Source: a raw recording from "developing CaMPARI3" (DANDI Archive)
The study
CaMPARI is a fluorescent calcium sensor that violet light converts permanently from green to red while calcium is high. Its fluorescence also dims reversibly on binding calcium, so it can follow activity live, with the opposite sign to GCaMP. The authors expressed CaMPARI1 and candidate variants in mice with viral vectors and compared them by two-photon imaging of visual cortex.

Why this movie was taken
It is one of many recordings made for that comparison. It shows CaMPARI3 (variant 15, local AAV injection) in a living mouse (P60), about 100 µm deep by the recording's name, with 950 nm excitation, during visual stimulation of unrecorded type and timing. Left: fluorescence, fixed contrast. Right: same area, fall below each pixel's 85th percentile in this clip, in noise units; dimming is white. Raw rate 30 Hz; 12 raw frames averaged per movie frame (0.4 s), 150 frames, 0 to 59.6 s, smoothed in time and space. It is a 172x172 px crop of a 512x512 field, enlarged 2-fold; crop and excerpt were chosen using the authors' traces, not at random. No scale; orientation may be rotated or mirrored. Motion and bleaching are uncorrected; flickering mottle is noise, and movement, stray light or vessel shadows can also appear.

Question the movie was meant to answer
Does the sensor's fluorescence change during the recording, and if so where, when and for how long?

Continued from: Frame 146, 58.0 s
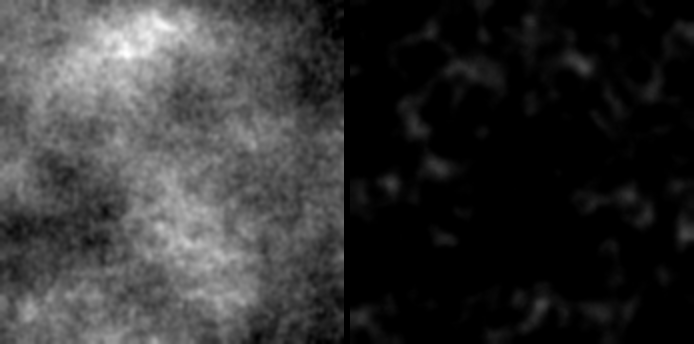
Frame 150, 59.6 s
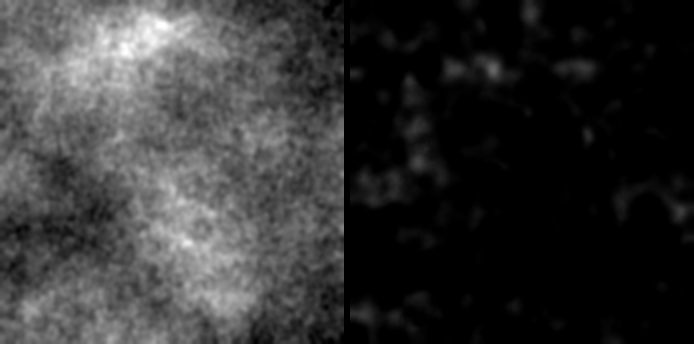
The tissue ends the clip quiet, with calcium probably low in nearly all neurons and processes. Most weak dimming away from the vessels fades by 58.8 s. The ring around the likely nucleus sharpens in raw fluorescence by 59.2 to 59.6 s, and neither it nor its surroundings dim, so that cell is probably at rest.

Between the brightest neuropil and the probable vessel, separate faint patches slowly link into a chain by 59.2 to 59.6 s. A dendrite or several processes could hold a little calcium there, but the signal is weak, builds without an abrupt onset and lies by a vessel edge, so movement or a small baseline change is as likely.

Over the clip, CaMPARI3 gave convincing soma-wide dimming in two neurons, each twice: one at the start and again near 39 s, the other near 9 and 20 s. The three transients seen whole lasted roughly 5 s. Weaker candidates are the event beside the vessel near 31 s, two sites beyond the ring near 41 to 43 s, and a faint return in the first neuron near 51 s. None can be tied to a stimulus.

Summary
In superficial mouse cortex, a firing neuron admits calcium through voltage-gated channels, then pumps and exchangers remove it. CaMPARI3 binds the calcium and dims, then brightens again as it releases it. Two neurons do this clearly, each twice. One, beside a faint ring that is probably cytosol around another cell's nucleus, was already dimmed at 0.0 s, recovered over about 5 s, and dimmed again near 39 s. The other dimmed near 9 s and, more strongly, near 20 s. The three transients seen whole rose within about 1.2 to 1.6 s, reached about a tenth below their surroundings, and took roughly 5 s in all, as expected if rapid entry gives way to clearance and sensor release. Smaller dimming of about 4 to 6% beside the probable vessel near 31 s, at two sites beyond the ring near 41 to 43 s, and within the first neuron near 51 s is less certain. Between events, brightness of the whole field, including the vessel shadow, fell and returned by up to about 6%, as at 28.8 and 42.4 s. Fine detail did not blur and sharpen in step, so a shared light change, perhaps from blood volume, fits better than focus alone; small movement also occurred. The clip ended mostly quiet.

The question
The movie answers this partly. Yes, the sensor's fluorescence changes, most convincingly as brief dimming confined to two somata. In the first it was present at 0.0 s and faint by 2.4 s, then returned from about 38.4 to 43.6 s, strongest near 39.6 to 40.0 s. In the second it lasted from about 8 s to 13 s, strongest at 9.2 s, and from about 20 to 25 s, strongest at 21.2 to 21.6 s. Their compactness, sharp onset, recovery and recurrence in the same cell favour calcium over bleaching, movement or field-wide drift. The site beside the vessel, peaking at 31.2 s, is ambiguous, as are the sites beyond the ring and weak neuropil dimming. Without stimulus timing, visual responses cannot be separated from spontaneous firing. The clip was chosen using activity traces, so event frequency is not representative.

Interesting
First, two neurons fired twice each, about 12 s apart in one and about 39 s apart in the other, while the cell marked by the ring showed no clear transient. A faint, partial dimming at 49.6 to 52.4 s hints at a third, weaker load in the first neuron, though its gradual rise and quicker fall are unlike the others. Confidence is high that each pair comes from one soma, low for the third; traces aligned to stimulus times would test tuning.

Second, weak dimming is largely shared by neuropil and vessel shadow. Calcium-insensitive GFP in mouse visual cortex also changes brightness as vessels dilate and constrict (PMC12119086). Confidence in a shared change is fairly high, in its cause low; a vascular dye and a calcium-insensitive fluorophore imaged alongside would separate blood, movement and real neuropil calcium, and would also test the recurring spot below the vessel at about 34 and 43.6 s.

Third, the soma transients rise faster than they recover: half of the dip is regained about 1.6 to 2.4 s after the peak. Calcium clearance, repeated spikes or release from CaMPARI3 could set the tail. CaMPARI1 is slow and CaMPARI2 releases calcium faster (PMC6202339), but this variant's rate is not given. Confidence in the asymmetry is fairly high, although smoothing blurs its timing, and in the cause low; cell-attached recording during imaging, compared with the purified sensor's release kinetics, would help.

